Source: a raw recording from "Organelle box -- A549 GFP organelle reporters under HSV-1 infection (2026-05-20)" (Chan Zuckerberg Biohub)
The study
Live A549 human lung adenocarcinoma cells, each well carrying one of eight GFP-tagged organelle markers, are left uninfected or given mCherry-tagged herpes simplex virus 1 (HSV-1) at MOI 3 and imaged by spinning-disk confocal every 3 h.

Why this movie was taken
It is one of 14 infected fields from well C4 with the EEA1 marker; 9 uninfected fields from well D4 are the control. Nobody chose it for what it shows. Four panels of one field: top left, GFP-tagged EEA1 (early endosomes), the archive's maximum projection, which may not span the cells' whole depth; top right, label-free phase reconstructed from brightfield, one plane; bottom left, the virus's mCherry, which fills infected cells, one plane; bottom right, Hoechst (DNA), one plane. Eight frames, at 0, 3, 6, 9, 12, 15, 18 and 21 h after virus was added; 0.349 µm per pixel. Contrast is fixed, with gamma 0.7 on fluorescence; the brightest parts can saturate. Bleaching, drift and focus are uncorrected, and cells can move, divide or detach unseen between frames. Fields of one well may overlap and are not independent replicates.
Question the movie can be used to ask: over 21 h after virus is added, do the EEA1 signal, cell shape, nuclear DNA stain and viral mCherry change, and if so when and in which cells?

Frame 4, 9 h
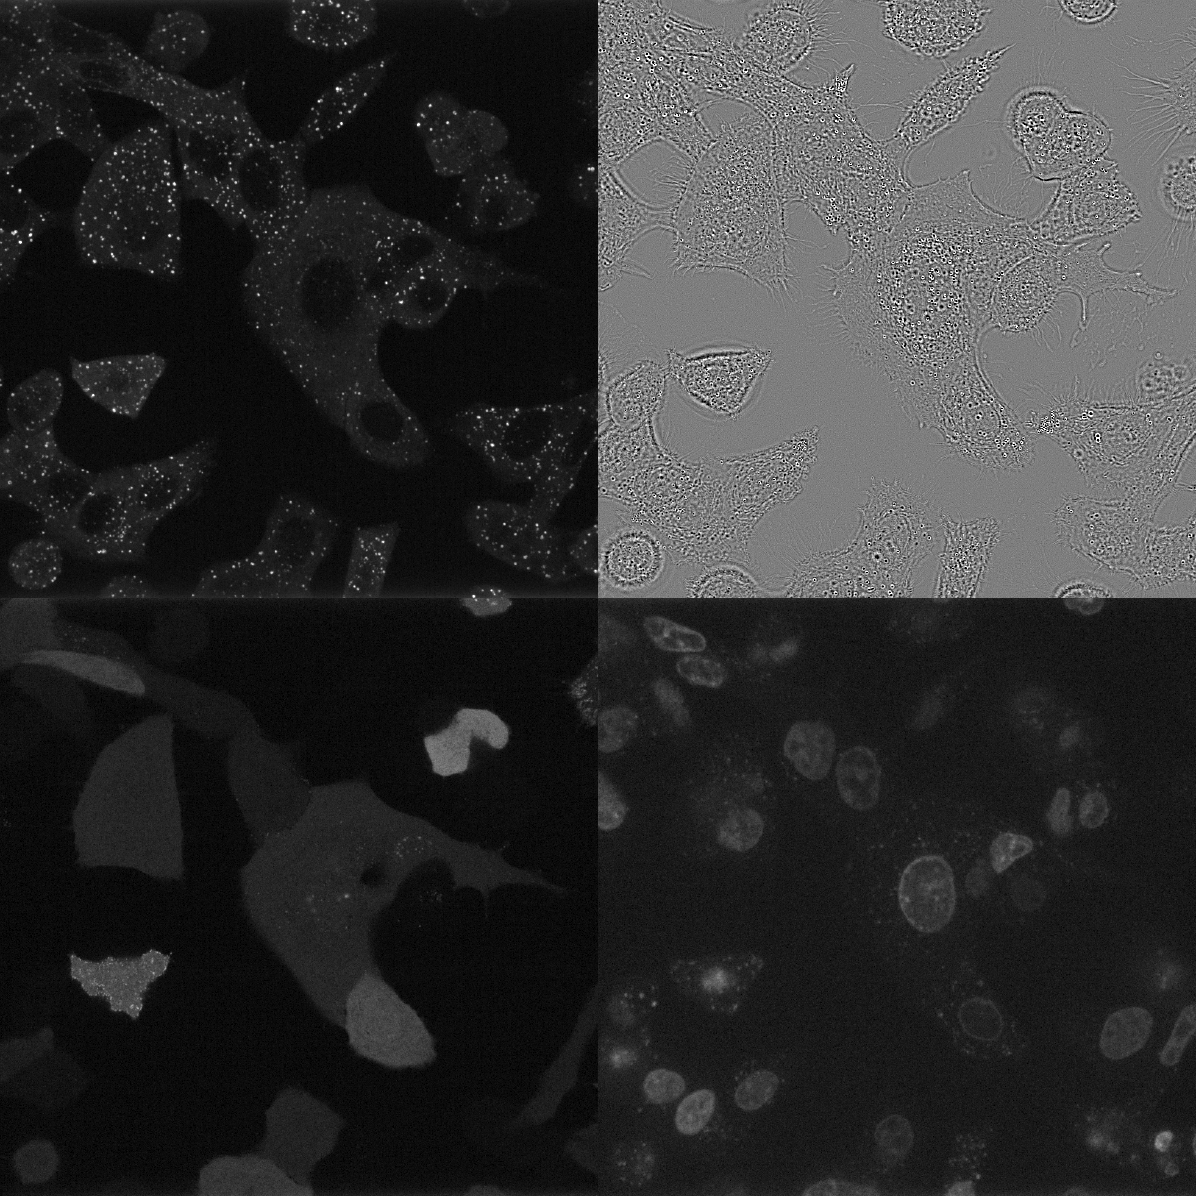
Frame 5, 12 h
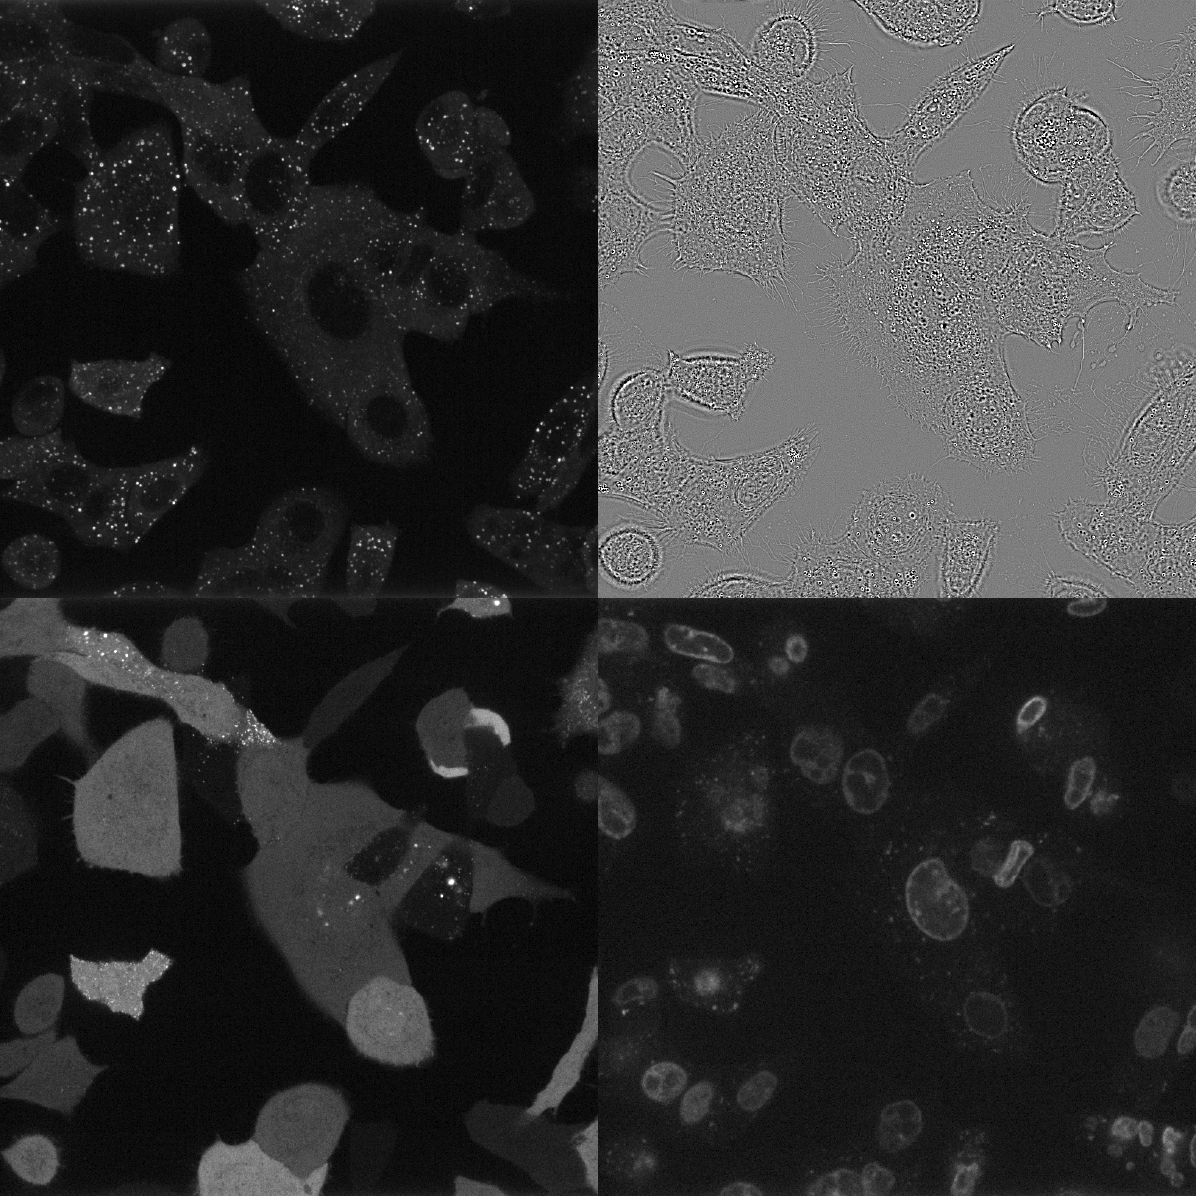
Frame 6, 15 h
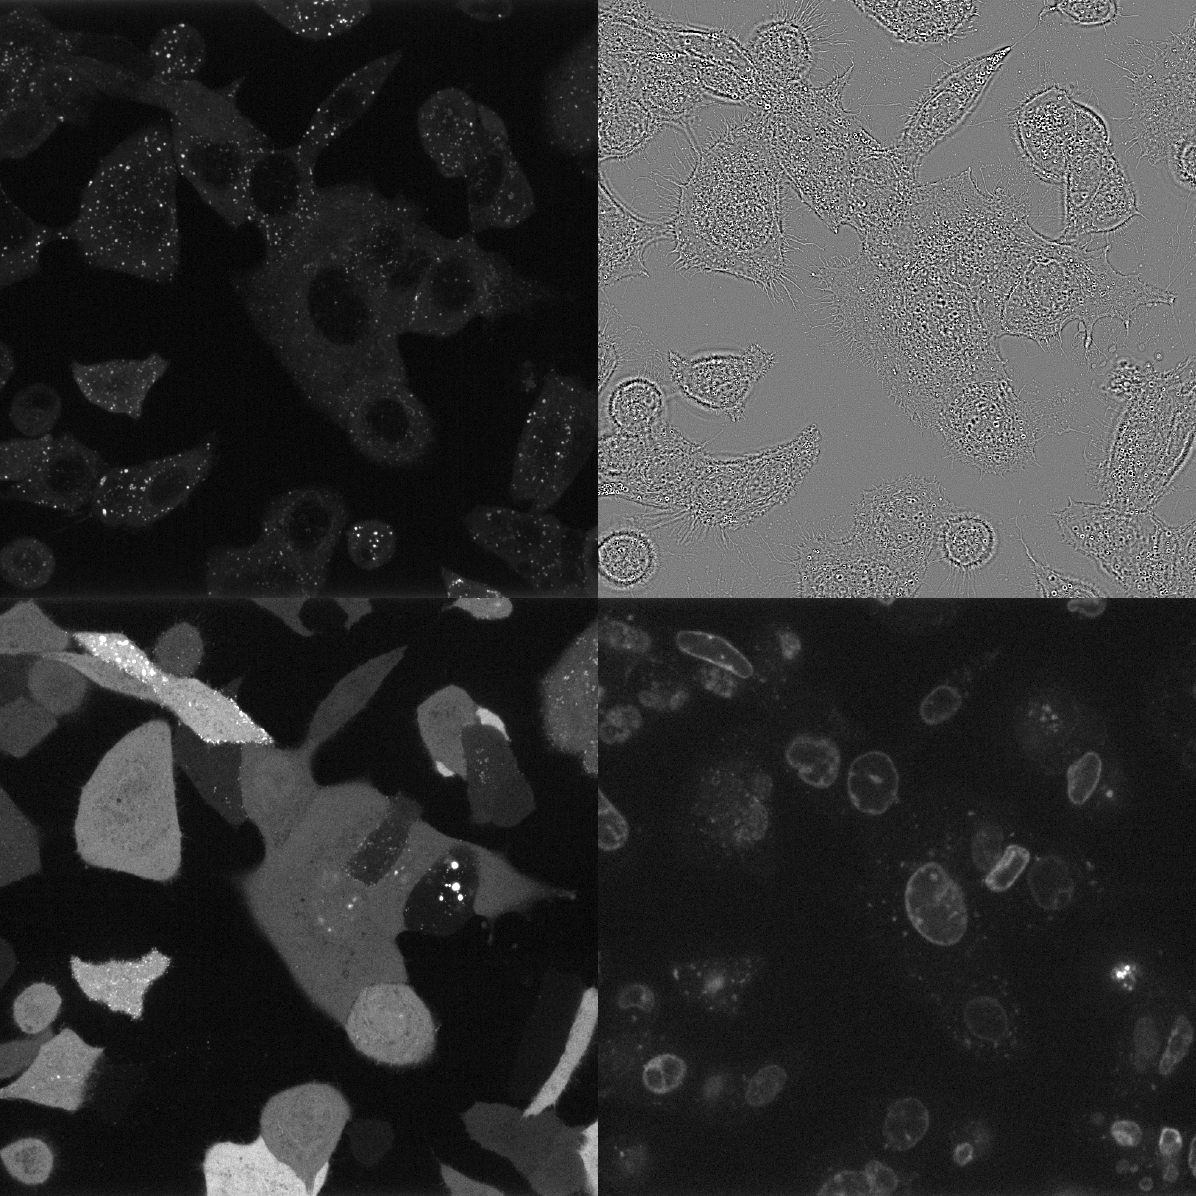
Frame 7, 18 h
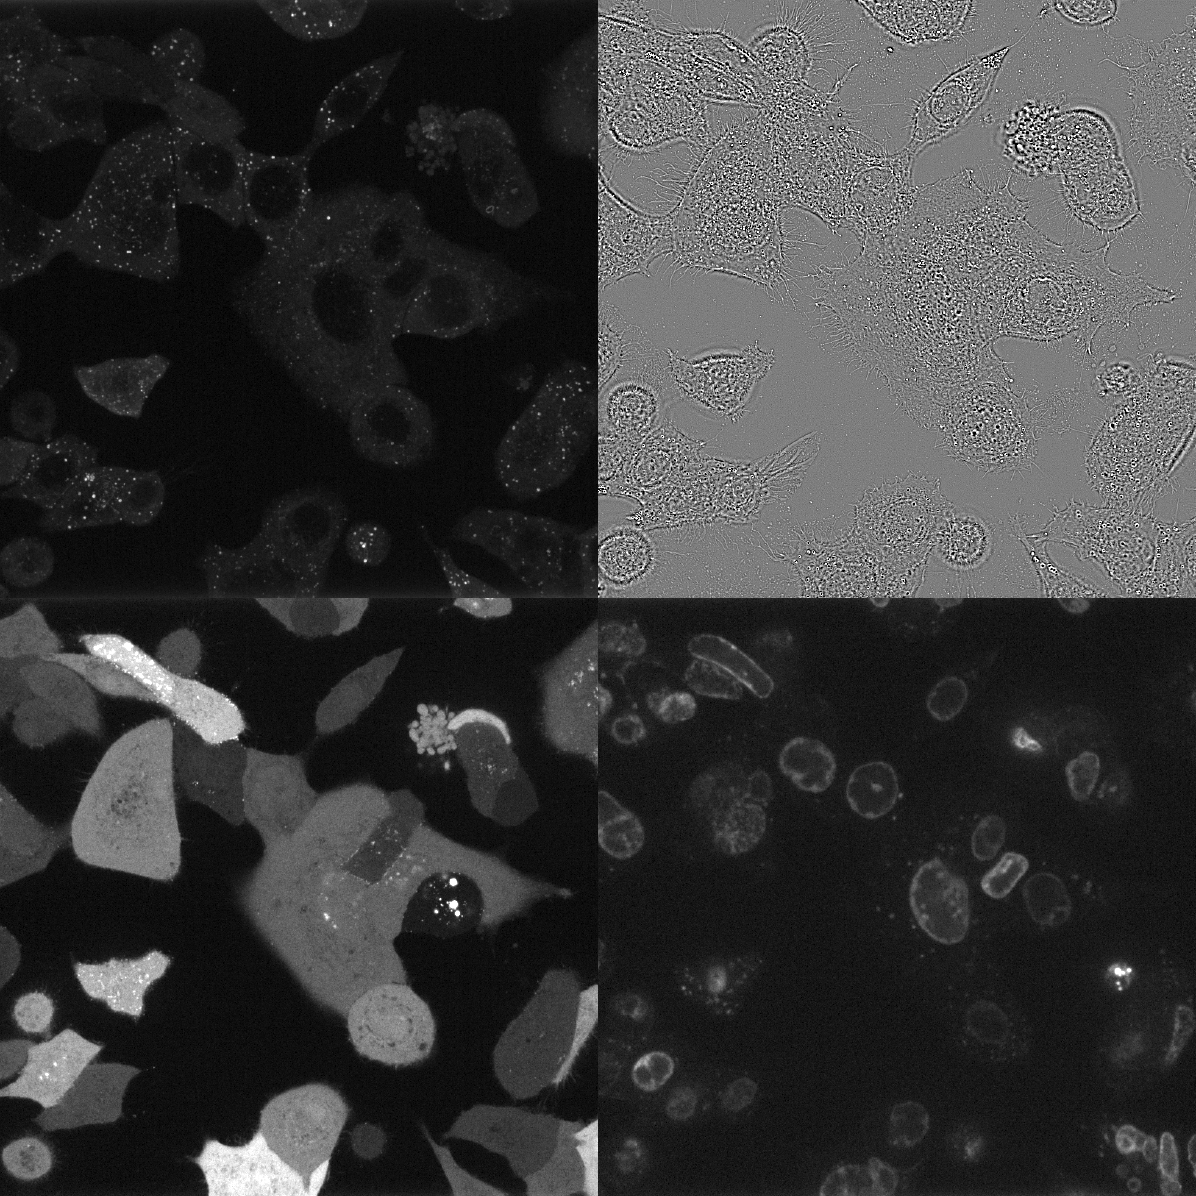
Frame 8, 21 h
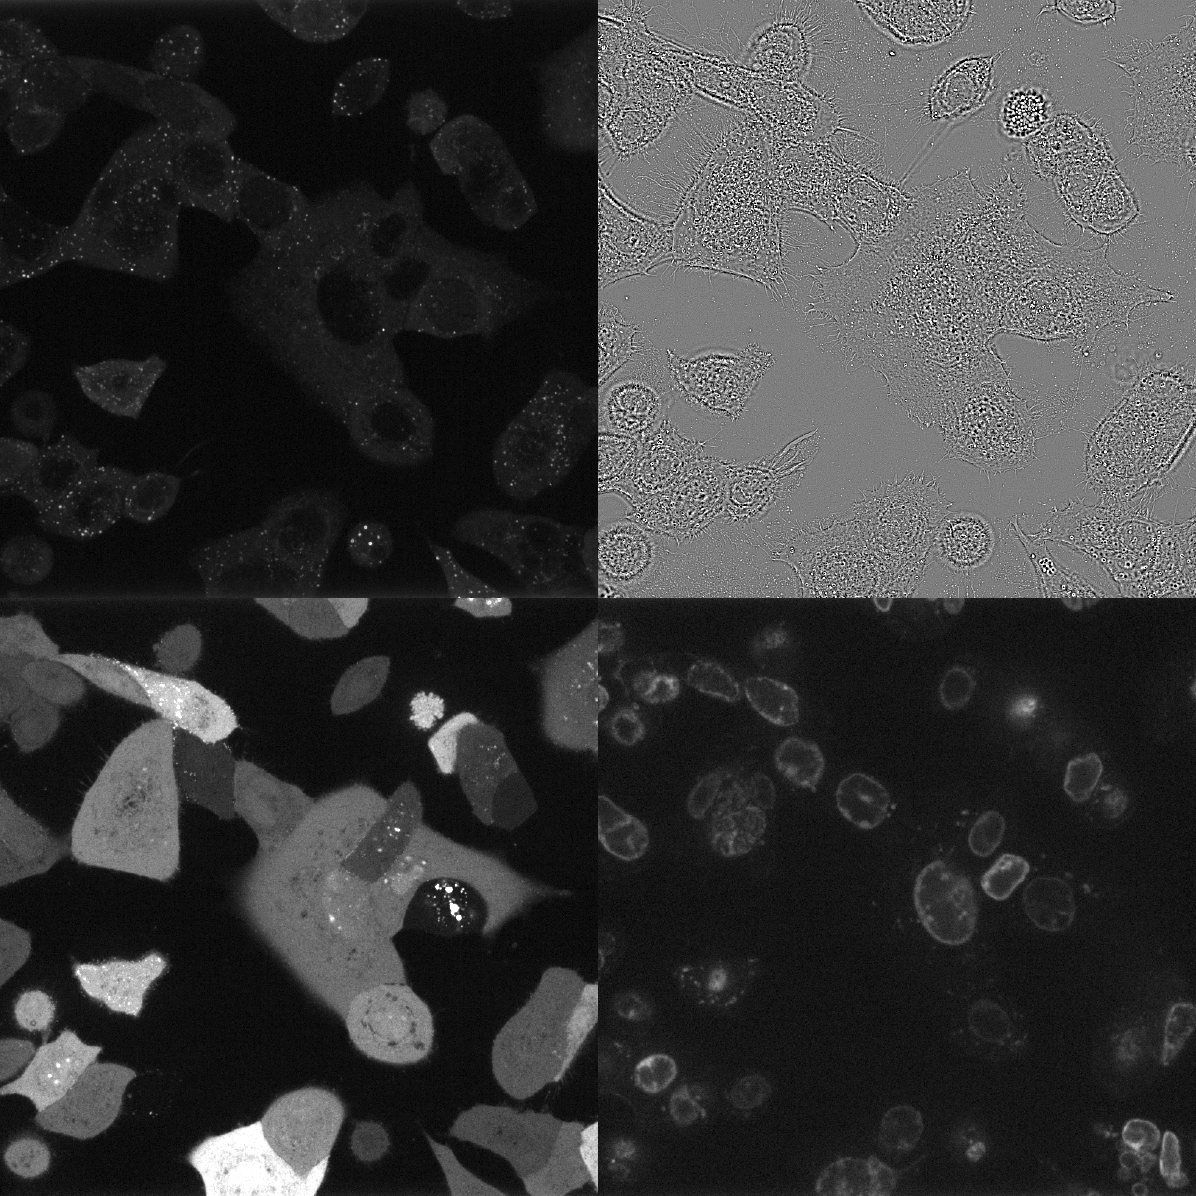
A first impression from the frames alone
Viral mCherry condenses into large bright bodies over one nucleus while that cell's cytoplasm stays almost dark. Seen: specks appear over this nucleus at 9 h, become a few large saturating bodies by 12-15 h and are more numerous at 21 h, while the cytoplasm is the dimmest of any adherent cell in the interior. Other infected cells mostly show the reverse, a bright diffuse fill with small specks. Known: HSV-1 capsids assemble in the nucleus, and mis-tagged capsid protein can aggregate there. Inference: the tagged product is being trapped in nuclear assemblies, perhaps because infection stalls before egress or because a cofactor for dispersal is missing. Alternatives are endosomes or lysosomes above the nucleus filled with neighbours' mCherry, or a dying cell.

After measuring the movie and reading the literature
Viral red protein clumps in one nucleus
In 1 of 91 nuclei scored 21 h after herpes virus was added, most of the virus's red signal over the nucleus sits in a few large lasting clumps while the rest of that cell stays almost dark; this resembles the known dead-end clumping of tagged viral shell protein, but the tagged protein is not named and depth was not resolved.

What is missing comes first: the decisive tests, a z-stack with lamin and LAMP1 and the name of the tagged viral gene, cannot be run here. The pattern is real but rare: 1 of 91 nuclei at 21 h in three infected fields from one well, and 0 of 54 in an uninfected field.

The cell is an A549 cell tucked against a large infected neighbour. No red signal shows to 6 h; specks appear over its nucleus at 9 h, and by 12-15 h a few bodies saturate the display. The rest of the cell stays nearly dark. It is infected: diffuse signal exceeds uninfected nuclei (14.3 against a mean of 3.4) and its DNA has moved to the nuclear rim.

At 15-21 h, 935 of 939 bright pixels lie inside the nuclear outline, though the nucleus is only 42-60% of the cell. At 9 and 12 h this was not so clear (3 of 5 and 5 of 11 foci). From 15 to 18 h the bodies keep their arrangement to 1.35 pixels while the nucleus moves about 16, better than all 400 random trials; the 18-21 h step is weaker. EEA1 is not raised there. Vesicles pinned over the nucleus are therefore less likely, not excluded.

Body signal rises at least from 41,800 to 56,600 over 15-21 h while diffuse signal stays near 14. Dimness alone does not explain it: 18 of 19 dim cells hold under 10% in bodies. A rounded, blebbing cell in another field resembles it, but is sick. Elsewhere bodies over one bright cell's nucleus mostly vanished by 15-21 h, which speaks against a dead end there.

Projection or averaging did not create the bodies: mCherry and Hoechst are single slices, and the bodies persist over four frames. But single slices cannot show depth, saturation makes body totals lower bounds, 3 h gaps hide how bodies form, and the EEA1 projection could hide a local rise.

The best explanation, inferred, is aggregation of a viral structural fusion, most plausibly a capsid protein. The nearest paper opened, PMC3432071, describes large nuclear aggregates of tagged VP26; a review calls them assemblons. Against it, red tags aggregate least, and the record says the mCherry fills cells. A stall before egress is untested. What is left as new is one live cell's time course, too little for a claim of a switch.

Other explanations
1. Lysosomes or endosomes above or below the nucleus filled with a neighbour's mCherry (about 15%). For: single slices; the cell is cupped by a bright cell; 9-12 h foci are only partly nuclear. Against: at 15-21 h 935 of 939 bright pixels are within the nuclear outline though it is 42-60% of the cell; arrangement kept over 3 h (15 to 18 h); no EEA1 rise. LAMP1 not imaged. Vesicles pinned to the nucleus would also move with it, so motion does not exclude this.

2. Low expression merely unmasking ordinary foci (about 5% as the whole account). Against: 18 of 19 dim cells (diffuse 8-35) hold <10% in bodies; the target is the only exception.

3. Dying cell (about 8%). For: the C_4_5 look-alike is rounded and blebbing, and the target compacts. Against: adherent with a smooth ring nucleus to 21 h.

4. Variant virus or altered tag product in that cell (about 10%). Untestable here; fits a 1-in-91 rate, and two adjacent nuclei carry smaller foci, but so does a distant cell.

5. Imaging or display artefact (about 2%): persists over four frames, absent from the uninfected field.

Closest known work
Nearest: PMC3432071 (opened, passages), Nagel et al. 2012. Same: large nuclear aggregates of fluorescently tagged HSV-1 VP26, depending on tag, cell type and stage; they hold capsid proteins, often lack capsids, and are neither ICP8 replication compartments nor PML bodies; late in infection mRFP-VP26 and parental virus form them. Different: fixed Vero in the passages read, no A549 there, no per-cell time course against a diffuse pool, and the tag is known. What is left as new: only a live 3-hourly record, in one A549 cell, of bodies growing while diffuse signal stays flat.

PMC4664988 (opened), review with PRV VP26 fusions. Same: "assemblons" as dead-end aggregates, also with wild-type virus; mCherry-VP26 gives few. Different: PRV, PtK2 cells fixed at 6 h.

PMC2913958 (opened, passages). Capsid aggregation with a VP26 mutant; electron microscopy, no live single cells.

PMC6570482 (opened, passages). Extreme cell-to-cell variability and abortive HSV-1 infection; ICP4 reporter, no capsid bodies.

PMC7948757 (opened, passages). Staged reporters with gC- or gM-mCherry; not nuclear bodies.

PMC8123221 (abstract only). ICP4 nuclear condensates; different protein.

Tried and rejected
Automatic Hoechst segmentation caught only part of the dim target nucleus; used for the empty control, uninfected baseline and as centroids for a check. The >3x-background survey mostly found cell edges; only its zeros are used. The four-largest-body match for 15 to 18 h gave 5.9 px RMS, no better than chance, because one body had merged; matching by position gave 1.35 px, then retested with a fair null. The binomial p-values printed in a check are rejected: saturated plateaus were counted as many separate peaks. The 15% body share of an upper-left cell fell to 1% with a narrower disc. Hoechst at the bodies was inconsistent (37 vs 32, 34 vs 34, 34 vs 34, 31 vs 34). Phase gave no consistent body signature. Dark-cell segmentation failed in a check and was redone in a check. The 12 h whole-cell diffuse sum is contaminated by the neighbour and was not used.

